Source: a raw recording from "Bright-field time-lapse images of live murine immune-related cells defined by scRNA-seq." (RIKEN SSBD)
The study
The depositors filmed single live mouse cells, then isolated each with an automated cell picker and assigned its type by single-cell RNA sequencing. One set covers three cell lines (T cell, leukemia, hematopoietic progenitor), the other primary blood CD4+ T, CD8+ T and B cells.

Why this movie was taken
It is one of many recordings pairing a cell's appearance over time with its sequenced type; it was not chosen for an event. This cell was typed as the leukemia line; the three lines were apparently imaged as a mixture (inferred from the file name). Greyscale bright field, Nikon Ti2-E, 20x objective, one focal plane, no fluorescent marker; brightness is optical contrast and depends on focus. 30 frames, 1 min apart, 0 to 29 min. The field is a 32 x 32 µm crop, enlarged 4x from 100 x 100 px (0.08 µm per pixel as shown), so fine detail is limited. Contrast is fixed; no frames were dropped or averaged. The crop appears re-centred on the cell in each frame, so travel across the dish cannot be read. No treatment or stimulus is recorded; medium, temperature and substrate are unknown.

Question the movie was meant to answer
What do the outline, surface and internal texture of this cell look like over 29 min, and do they change?

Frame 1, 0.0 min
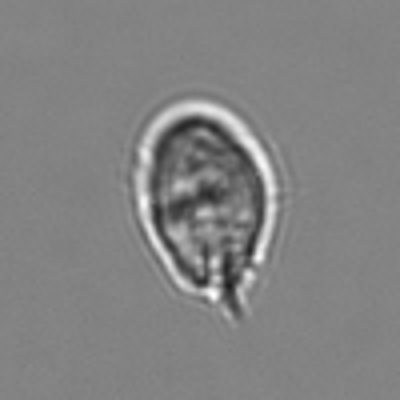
This is a single mouse leukemia cell, a blood-lineage cell that normally grows without forming tissue contacts. Beneath its plasma membrane lies a thin actin-myosin cortex; inside are a nucleus, which in leukemia lines usually fills much of the cell, and cytoplasm packed with mitochondria and vesicles. In leukocytes generally, cortical tension rounds the cell, while local actin assembly pushes out protrusions and myosin contraction pulls in a rear, or uropod. With no recorded stimulus, the movie probes how the cell's outline and interior behave on their own, to be paired with its sequenced identity.

At the start the cell is intact and polarised rather than spherical: its body is an egg of roughly 9-10 by 13-14 µm, with one broad, smooth pole and one tapered pole. The continuous refractile edge suggests a sealed membrane, and no blebs or swelling hint at death. From the tapered pole it extends a thin process 2-3 µm long, flanked by ridges or folds converging on its base. This resembles a uropod with a retraction fibre, but a protrusion or adherent debris is possible, and direction of travel is unknown. The mottled interior probably reflects organelles and nuclear texture; no nuclear boundary can be drawn with confidence.

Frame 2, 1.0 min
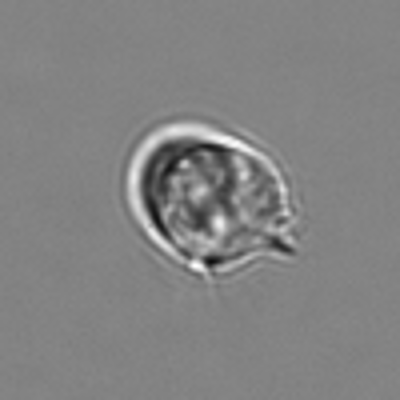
The cell is actively reshaping its cortex: within a minute the smooth egg has become a lopsided body, with a broad rounded side and a lower-profile lobe opposite. The lobe's edge is much less refractile than the rounded side, so it is probably thinner and partly spread, as when actin assembly pushes a leukocyte's margin outward, though tilt or focus could contribute.

The cell now carries two projections, a short stout spike at the tip of the lobe and a fine thread from a bright point on its flank, with a concave margin between them. Such an inward curve suggests membrane and cortex pulled taut between two holding points, perhaps adhesions, but contact with the dish cannot be seen. The spike may be the earlier process carried round as the cell turned, or a new one; a one-minute gap cannot decide. This much remodelling weakens the reading of a fixed single uropod. The interior has also rearranged, while the edge remains intact and free of large blebs.

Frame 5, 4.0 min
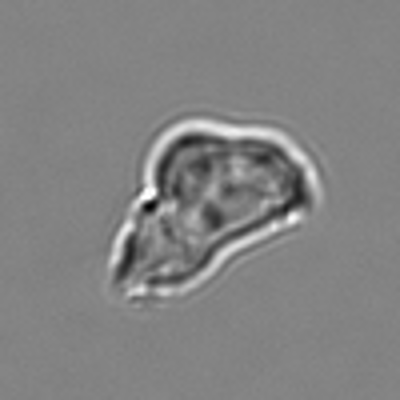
The cell is running a fast amoeboid shape cycle, redistributing its contents and rebuilding one end while a smooth, rounded side persists. It first draws into a smoother oval with small projections at one end and a faint, thin bulge on its flank, which could be a brief membrane veil or a bleb. By 3 min it has a rounded body about 10 µm across joined through a neck to a stubby tail about 5 µm long. By 4 min it has stretched to roughly 17-18 µm, bent, with a broad body and a wider second lobe beyond a sharp notch, where a refractile point sits beside a dark core about 1 µm long.

Such speed suggests actomyosin tightening part of the cortex while cytoplasm moves into less tense regions, with actin assembly possibly extending the lobe. The notch may mark a local contraction or fold. Unequal lobes and one-sided indentation argue against cytokinesis. The smooth side has faced broadly the same way since the start, so some polarity may underlie the changing outline. The tail could be a uropod or a new protrusion, since travel is hidden. The fine projections seen at 1 min are no longer recognisable, so they were short-lived or retracted. The edge remains continuous, consistent with a living cell.

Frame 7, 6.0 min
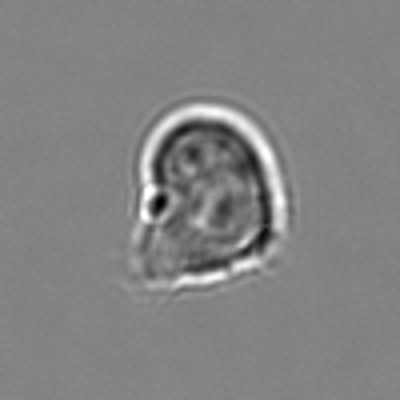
The cell retracts its bent extension and gathers its contents into one compact body, while keeping a difference between its two ends. By 5 min it is a shorter, thicker oval with only a shallow waist, and the end of the former second lobe carries a fringe of fine projections about 1-2 µm long. By 6 min the opposite pole is a smooth dome, and the fringed end has become a flatter, low-contrast margin with a thin corner. The fringe could be actin-driven ruffles or filopodia on an advancing edge, or retraction fibres at a withdrawing rear; hidden travel leaves both open. Cortical tension probably rounds the dome.

At the old neck, a strongly refractile spot with a dark core, about 1.5 µm long, now sits at the flank. The notch at 4 min carried a smaller spot with the same bright and dark pairing in nearly the same place, so a fold that stayed or deepened at the neck is the simplest reading. Granules lay just inside this region at 5 min, so a vesicle or attached debris remains possible. A curved internal boundary at 5 min, partly recognisable at 6 min, may be the nuclear edge, which would place the nucleus in the larger lobe. The neck has widened without separation, further weakening cytokinesis.

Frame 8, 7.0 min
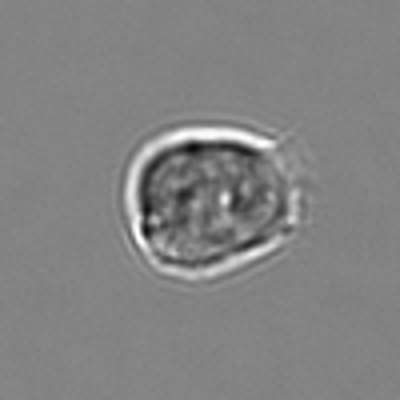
The cell completes its contraction into a compact, nearly round body about 12 by 13 µm, having lost both the flank indentation and the extended corner. Cortical tension probably now acts more evenly around the body, since a smooth, strongly refractile edge covers most of it.

One end stays different: there the edge fades and a faint, ragged veil reaches 1-2 µm beyond the body, with a fine thread at one corner. This is probably a thin, actin-supported membrane sheet or a remnant of the withdrawn margin; a ruptured membrane is unlikely because the interior remains dense and the cell has not swollen. The veil lies at a different side from the thin margin at 6 min, so the cell either turned or withdrew one margin and made another.

The large refractile flank spot is gone, which favours a transient fold that smoothed out, though a vesicle leaving focus or debris detaching remains possible. The interior has been reshuffled into finer granules, and the possible nuclear edge can no longer be followed with confidence.

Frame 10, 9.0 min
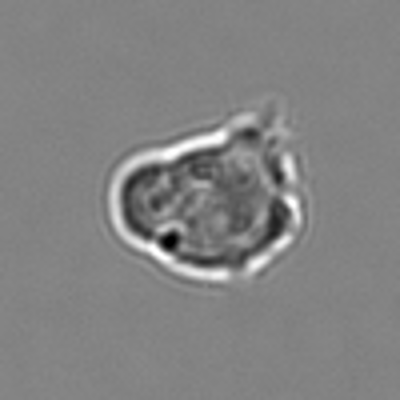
The cell breaks its rounded state and polarises again, protruding from the side that carried the ragged veil. By 8 min a blunt bulge with a continuous edge has replaced the veil, bounded by a sharp refractile notch. This supports a living, remodelling membrane there rather than a rupture. By 9 min the bulge has given way to a broad, uneven margin with a faint corner projection about 2 µm long, perhaps a bleb converted into actin-supported ruffles, though one-minute sampling cannot show that conversion.

The opposite pole has narrowed to a smooth dome about 7-8 µm wide behind a shallow waist, probably where the cortex contracts. A curved boundary in the broad half, visible at 8 and 9 min, may be the nuclear edge, with cytoplasm between it and the margin. Granules stay in the narrow pole.

At the waist, a dense-looking body 1.5-2 µm across with a bright rim appears by 9 min. It could be a vacuole, droplet or membrane fold; focus can reverse its contrast, so its contents are unknown.

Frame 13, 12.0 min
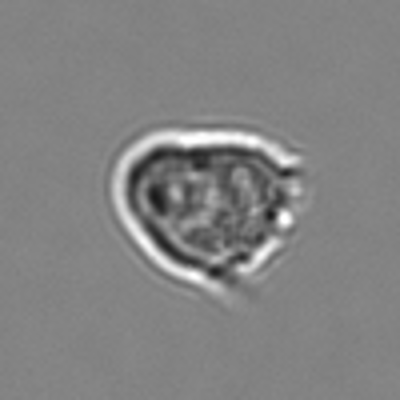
The cell keeps its two-ended organisation while rebuilding the ragged end, so this polarity is steadier than the early shape cycling suggested. The broad margin carries a row of small bead-like points at 10 min, tightens into a more compact, rounded face at 11 min, then reopens by 12 min into an uneven margin with a refractile knob and a tapering process about 2 µm long at one corner. Such turnover within a minute fits actin-supported ruffles or short protrusions forming and collapsing, though retraction fibres at a rear would look similar.

The opposite dome stays smooth throughout. Its waist deepens on one side at 10 min and has disappeared by 12 min, probably as a local contraction relaxed and cytoplasm refilled the neck.

The dense-looking body stays on the other side of the waist through 11 min. Its persistence would suit a vacuole or droplet, but its core never separates from the edge and it resembles the refractile spots at the neck at 4 and 6 min, so a lasting membrane fold fits equally well. By 12 min it is gone from there. A fainter oval inside the dome, now clear of the edge, may be the same body moved or defocused, or a different structure revealed as a fold opened.

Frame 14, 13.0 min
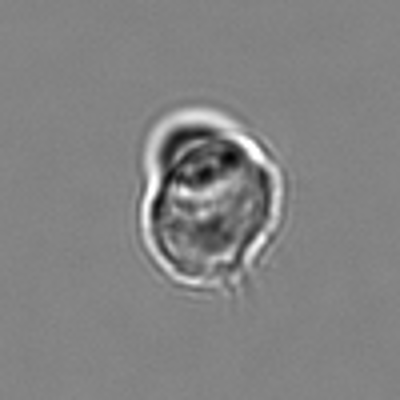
The cell pulls in most of its ragged margin and pushes out a smooth bulge roughly opposite what remains of it. The bulge is about 7 µm wide and stands 2-3 µm beyond a shoulder on one flank. It looks free of granules, and a curved line beneath it continues the body's contour. This resembles a bleb, in which pressure from cortical contraction lifts membrane off the cortex and clear cytoplasm fills the gap, the line being the old cortex. A smooth actin-driven lobe or an out-of-focus dome, with the line an optical fringe, could look similar.

The ragged margin has shrunk to a narrow tuft of threads 1-2 µm long, near where the corner process stood at 12 min, and the knob is gone. A tuft behind an opposite bulge modestly favours a uropod with retraction fibres, though hidden travel leaves this unproven.

Dense bodies now lie in a band beneath the bulge; one may be the oval seen in the dome at 12 min.

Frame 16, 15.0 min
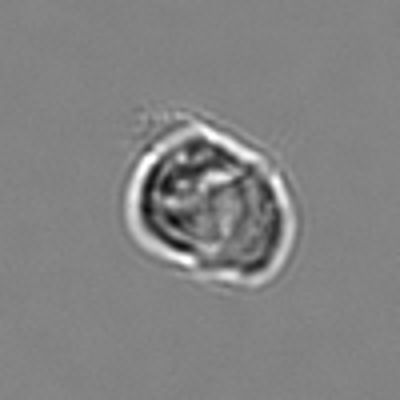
The cell dissolves its one-bulge layout within a minute and rebuilds its margin twice. By 14 min the clear bulge and the line beneath it are gone. Mottled cytoplasm now fills a broad, shallowly dented pole, as expected if the old cortex broke down and contents flowed into a bleb, though a focus change could also erase the line. The opposite end splits into a blunt lobe about 4 µm wide and a thin process 2-3 µm long, with a taut concave edge between them, perhaps a margin held at two points.

By 15 min both projections have been withdrawn, probably by cortical contraction, leaving a compact body about 11 by 13 µm with shallow indentations on opposite flanks. Dense granules crowd one half and finer, paler material fills the other, possibly nucleus, but no closed boundary confirms this. A faint beaded fringe now lies outside the granular half, roughly opposite the 13 min tuft. Unless the cell turned, this weakens my reading of that tuft as a stable uropod.

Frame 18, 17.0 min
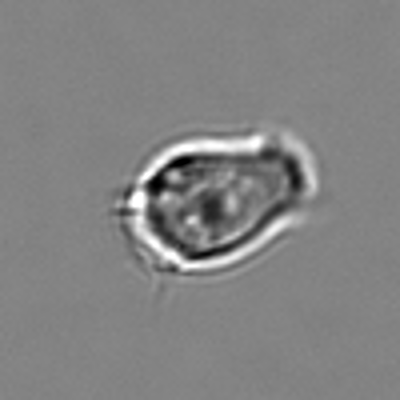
The cell rounds up, then stretches along a new axis, apparently pushing out from a side that first became ragged. At 16 min a smooth, tense-looking body about 11-12 µm across carries a blurred, knobbly cluster reaching roughly 4 µm from one end, probably ruffles or small blebs partly above or below focus. By 17 min a blunt lobe about 6-7 µm wide stands on nearly that side, and the cell is about 15 µm long. As with the veil and bulge at 7-8 min, cytoplasm may have filled a weakly supported margin, although the cell could also have turned. Gaps in the bright edge flank the lobe and may be folds where it joins the body.

The opposite pole now bears a refractile knob and fine threads 1-3 µm long, absent there at 16 min. Granules gather near it, while the lobe looks finer-textured. A lobe in front and a threaded uropod behind would fit, but travel is hidden, and this layout is at most one minute old.

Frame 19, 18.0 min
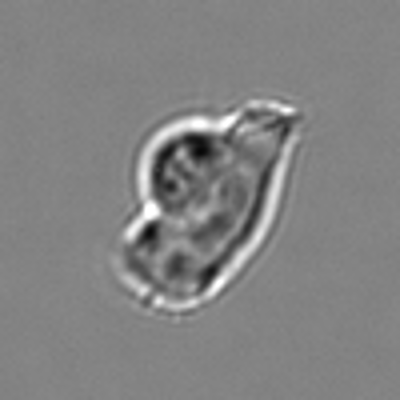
The cell stretches to about 19 µm, the longest seen so far, by extending both ends while one flank pinches inward. A blunt, granule-bearing lobe about 7 µm wide now stands beyond a sharp refractile notch, with a rounded bulge on the notch's other side and the opposite flank smooth and nearly straight. This probably reflects local cortical contraction or folding at the notch, pushing cytoplasm into softer regions on either side. As at 4 min, the one-sided indentation argues against cytokinesis.

The other end has narrowed to a pointed, low-contrast tip crossed by fine ridges, probably a thin actin-supported sheet folding or a margin collapsing as it withdraws.

The knob and threads of 17 min are gone, leaving only small beads on the new lobe. Unless the cell turned, that lobe grew from the threaded pole, which weakens my front-and-uropod reading. Granules now occupy both bulge and lobe, so no nuclear position can be assigned.

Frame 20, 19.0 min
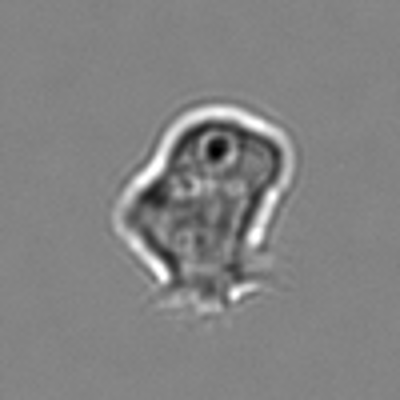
The cell gives up its stretched form and returns to a two-ended layout, probably by contracting its cortex and drawing its contents into a shorter body. The notch has opened into a shallow waist, supporting a transient contraction or fold there, and the pointed tip is gone. A smooth dome now caps one end. Both flanks run nearly straight toward the other end, where the refractile edge breaks off into a low-contrast fringe about 10 µm wide, with threads splayed sideways. Unless the cell turned, this fringe replaced the beaded lobe of 18 min. It could be thin, actin-supported ruffles or retraction fibres at a withdrawing margin; the still-dense interior argues against rupture.

A round, dense-looking body about 1.5 µm across, with a bright ring, stands out inside the dome, possibly one of the granules in the 18 min bulge brought into focus. Lying away from the edge, it is more likely a vacuole or droplet than a fold, but identity with the 9-11 min body is unproven.

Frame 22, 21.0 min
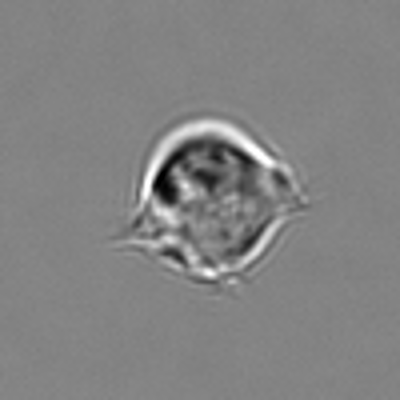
The cell contracts into a compact egg, then loosens its margin again and extends two pointed corners from opposite flanks. By 20 min the splayed fringe has been drawn in and the body measures about 11 by 14 µm. A thin, creased cap lies beyond a curved line at the formerly fringed end. The cap may be withdrawn membrane in folds, or a shallow bleb over older cortex. On one flank, faint threads about 3 µm long leave through a gap in the refractile edge.

By 21 min a pointed corner stands near that gap, so it may have grown from the thread site. A tapering process 2-3 µm long extends from the other flank, with ridges at its base. Actin-supported sheets folding, or membrane held at adhesions, could produce such corners, while the dome between them stays smooth, as under cortical tension.

The ringed body persists in the dome at 20 min despite the reshaping, strengthening the vacuole or droplet reading. It cannot be identified among irregular dense patches at 21 min, so it moved, deformed or left focus.

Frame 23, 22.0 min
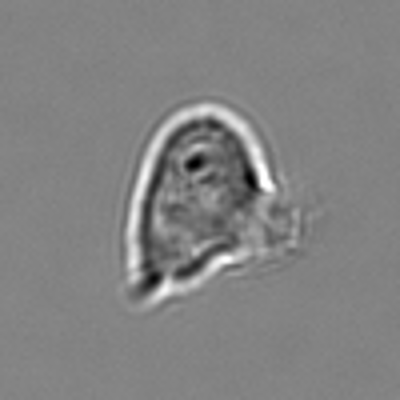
The cell stretches its smooth dome into a narrower, taller body while rebuilding both corners, so it keeps one stable pole and a changeable opposite side. From dome tip to the farther corner it now spans about 17 µm. One pointed process has become a blunt, thick-edged corner; near the other, the refractile edge stops abruptly and a faint, ragged veil reaches about 3 µm outward. The veil is probably a thin, actin-supported sheet, perhaps widened from the pointed corner, although a collapsing margin could look the same.

Between the corners, the creased, outward-bowed margin has drawn in to a concave edge. As at 1 min, this suggests cortex pulled taut between two held points, and its contraction may have pushed cytoplasm into the dome.

A dense body about 1.3 µm across, with a partial bright ring, is again distinct inside the dome. This favours the 19-20 min vacuole or droplet having been defocused or displaced at 21 min, though its identity remains unproven.

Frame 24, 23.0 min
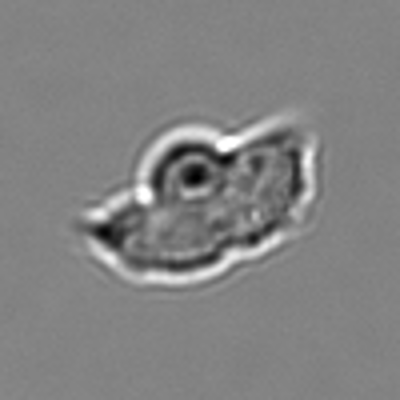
The cell reverses its last move: it collapses the tall dome into a low hump and spreads sideways to about 20 µm, equal to its stretch at 18 min. The hump, about 8 µm wide, rises roughly 3 µm between two sharp refractile notches, probably where the cortex contracts or folds. Cytoplasm likely flowed from the dome into the two sides. Where the ragged veil stood there is now a broad, granule-filled lobe, as if cytoplasm filled a weakly supported margin again, while the opposite corner remains pointed. The margin between them has changed from concave to bowed outward, as expected if pressure filled it or its tension relaxed; a turn of the cell could contribute.

The ringed body stays in the hump, its core now about 1.5 µm across within a more complete ring. Since it lies well inside the edge, as at 19 and 22 min, a vacuole, droplet or organelle cluster fits better than a surface fold, and a clear bleb is unlikely here. The dome is therefore less stable than I proposed at 22 min.

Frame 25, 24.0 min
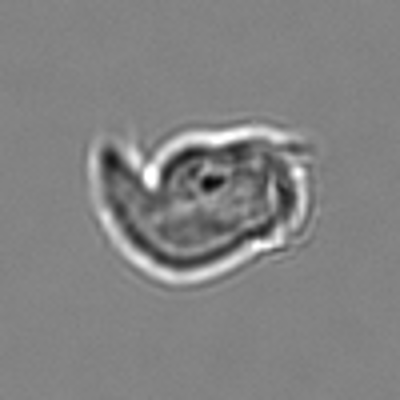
The cell bends into a comma shape and shortens to about 18 µm, probably as cortical contraction tightens one side while cytoplasm moves out of the hump. One of the hump's two notches has opened, so the hump now merges with the granule-filled lobe. The other has deepened into a sharp cleft, and beyond it the pointed corner has become a smooth, tapering arm about 4 µm long, swung toward the hump's side. The opposite flank is now one smooth, taut-looking curve. The lasting cleft suggests a local contraction or fold, still one-sided and so not cytokinesis.

At the far end, the lobe has drawn back behind a curved internal line, leaving a creased, clear cap about 2 µm deep with a fine thread at its corner. As at 20 min, this could be a shallow bleb or folded, withdrawn membrane.

The ringed body's core is now wedge-shaped, with its ring broken up, but it still lies well inside the edge. That position continues to argue against a surface fold, while the changed shape points to a deformable vacuole or a cluster of organelles rather than a stiff droplet; the domed hump may have produced part of the neat ring at 23 min optically.

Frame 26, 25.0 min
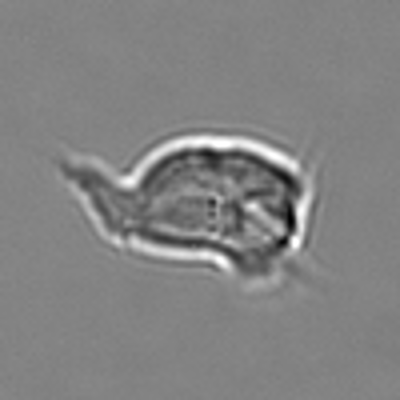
The cell straightens out of its comma shape and draws one end into a tail, stretching to about 20 µm. The smooth arm has swung outward and lengthened into a tapering, low-contrast process about 6 µm long. The cleft beside it has opened into a shallow neck, again favouring a transient fold or contraction. The opposite flank has gone from bowed to nearly straight, perhaps as the cortex was pulled taut along the new axis.

At the other end, the clear cap has gone, leaving a blunt face with straight ridges about 3 µm long converging on one corner, a faint veil beside it and fine threads outside. These ridges are probably membrane folds or actin-supported ruffles. This hand-mirror shape resembles a crawling leukocyte with a uropod, and the tail's continuity with the 23 min corner modestly supports that, though a long protrusion remains possible.

The dense core is no longer distinct. A row of dark points, each at the limit of resolution, lies 2-3 µm from its former site and may be granules, but cannot be tied to it. One frame without the core could mean defocus, so it neither supports nor rules out a vacuole.

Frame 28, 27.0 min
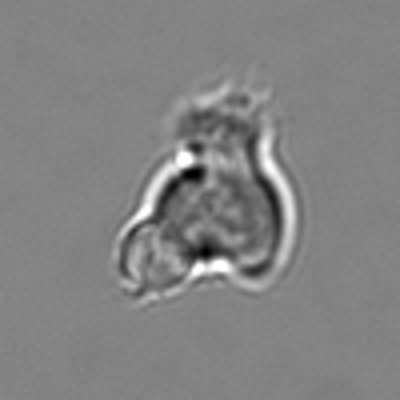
The cell fills its tail with cytoplasm, then gathers its contents into a three-cornered body. By 26 min the tapering process has become a blunt, granule-bearing arm about 7 µm long and 4 µm wide. Meanwhile the faint veil becomes a sharply creased flap, probably folded membrane or ruffles, and the end beside it rounds up. A uropod can hold organelles, but this rapid filling fits a weakly supported protrusion inflated by cortical contraction, so it weakens my 25 min uropod reading. A blurred dark spot about 1 µm across lies just inside the neck at 26 min and may be the earlier dense core, out of focus.

By 27 min the cell has a broad, ragged neck about 6 µm wide, a rounded lobe of similar width, and a smooth corner. It still spans about 19 µm to the tip of the ragged fringe, against 20 µm a minute before, but only about 16 µm without it. The fringe is either the collapsed arm after a turn or newly made from the smooth flank; the lobe could then be the filled flap or the shortened arm.

Two refractile notches, one between lobe and corner and one at the base of the neck, each lie over a dark core and probably mark local contraction or folding. Unequal lobes around several indentations still argue against cytokinesis.

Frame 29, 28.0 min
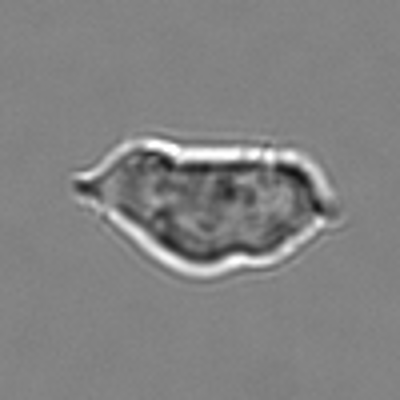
The cell pulls its three-cornered body into a spindle, drawn out at both ends to about 21 µm, slightly beyond the roughly 20 µm it reached at 18, 23 and 25-26 min. The ragged neck and the rounded lobe are gone. Each end now narrows to a small, low-contrast point 1-2 µm long, and one flank runs almost straight for 8-9 µm. This fits a cortex pulled taut between two ends, perhaps held by adhesions or being pushed out by actin assembly, though a turn of the cell could contribute. Neither point can be traced to a particular corner at 27 min.

A refractile edge now covers nearly the whole body, so the neck's ragged margin was probably withdrawn or smoothed rather than ruptured. The notch has opened, or been replaced by, a shallow dent on one flank, again favouring a transient fold. With two similar tapered ends, no front or uropod can be assigned. Small dense granules lie mid-cell, but no nuclear boundary is clear.

Since 23 min the cell's projected area has stayed about a fifth larger than in its first 17 min, so beneath the changing outlines it has been more stretched or spread.

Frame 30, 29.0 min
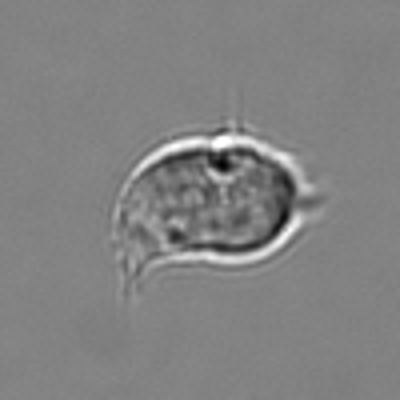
The cell contracts out of its spindle into a bean-shaped body about 15 by 10 µm, and its two similar ends become unlike. One end rounds into a smooth dome, leaving a blurred stub about 2 µm long, probably the former point not yet withdrawn. The other becomes a low-contrast, ridged margin whose hooked tip trails threads 3-4 µm long. This could be a uropod with retraction fibres or a folding actin-supported sheet, since travel stays hidden. Its projected area has dropped back to about the level of the first 17 min, ending the spread phase that began at 23 min.

The straight flank now bows outward, as if its tension relaxed. Beneath it lies a dense body about 1.5 µm across with a bright crescent, directly under a refractile spot with faint threads outside. The same pairing of bright spot and dark core marked the notches at 4 and 27 min and the old neck at 6 min, which favours an inward membrane fold over a free vacuole, though neither is proven.

Over 29 min the cell never kept one shape. Its smooth pole faced broadly the same way until about 22 min, with lapses, so a loose polarity probably underlay the early reshaping before it was lost. The edge stayed largely continuous and the cell neither divided nor showed clear signs of death, consistent with sustained, probably actomyosin-driven, amoeboid remodelling.

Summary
This mouse leukemia cell behaves as a restless amoeboid cell. Its actomyosin cortex probably tightens in some places and yields in others, so cytoplasm shifts between lobes while thin, possibly actin-supported margins form and collapse.

The cell began as an egg with one fine process (0 min), bent to about 17-18 µm (4 min) and contracted to a nearly round body (7 min). From 9 to 12 min it held a smooth dome opposite a ragged margin, a layout that returned in varied form at 19-22 min. A clear, bleb-like bulge appeared at 13 min and was gone by 14. The cell was compact at 15-16 min, stretched to about 19 µm by 18 min, and was egg-shaped again at 20. From 23 to 28 min it stayed more spread, with a projected area about a fifth larger than in the first 17 min: humped and 20 µm long (23 min), tailed (25 min), three-cornered (27 min) and a 21 µm spindle (28 min). It ended bean-shaped and smaller (29 min).

The smooth side faced broadly the same way through about 22 min, with lapses, and then lost that direction. The notches reopened without separation, so they were not cytokinesis. The interior stayed dense and the edge largely continuous, as expected of a living cell.

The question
The movie answers the question partly. Outline: it changes clearly, usually within a minute; successive outlines overlap by about 75%. Surface: it alternates between smooth, refractile domes and ragged, low-contrast margins with threads or creases (9, 19, 29 min). Internal texture: it is always mottled and granular, and its pattern shifts, but focus and cell rotation may cause some of this. I could not identify the nucleus reliably; the curved boundary at 9 min is only a candidate. Travel, adhesion and true front or rear remain unknown. Compared with other recordings of the set, two further leukemia-line cells reshaped as much (about 66-74% overlap), but a third stayed round (91%), as did one T-line and one progenitor-line cell (90-91%). Strong reshaping therefore recurs in this line but does not mark every cell in it, and five comparison cells cannot show a line difference.

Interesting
1. Ragged margins were followed by filled lobes on about the same side three times (7-8, 16-17, 22-23 min), as if weak cortex yielded to pressure. This was not the rule: over the 29 one-minute steps, the least refractile stretch of edge moved inward 20 times and outward 9, so withdrawal was commoner. Low confidence, since the cell may turn and an extended margin is likelier to retract. Test: film actin and membrane markers every 1-2 s, with and without myosin II inhibition.

2. Dense, bright-rimmed bodies may be of two kinds. Some hug the edge, often beside a refractile spot (4, 6, 9-11, 27, 29 min), which favours membrane folds. Another lay well inside the dome or hump at 19-20 and 22-24 min, which favours a vacuole, droplet or organelle cluster; another leukemia-line cell also shows a dark body near its smooth pole. Moderate confidence in the split, low in identity. Test: focus stacks with membrane, lipid and fluid-uptake dyes.

3. A smooth pole facing one way while the opposite margin remodels resembles leukocyte polarity. Migrating T cells have a lamellipodium in front and a uropod behind [PMC2808253], and leukemic B cells gather endocytic vesicles in the uropod [PMC9763939]. The smooth, body-bearing dome could thus be the rear and the ragged margin the front, the reverse of reading every thread as a uropod. Some lymphoma lines protrude vigorously while oscillating on one spot [PMC9763939], so polarity need not mean travel. Low to moderate confidence, because uneven illumination can also brighten one side. Why the cell loses this direction and spreads after 22 min is unknown; spontaneous change, substrate, handling or light are all possible. Test: uncropped, faster imaging with front and rear markers, varying substrate, chemokine and light dose.

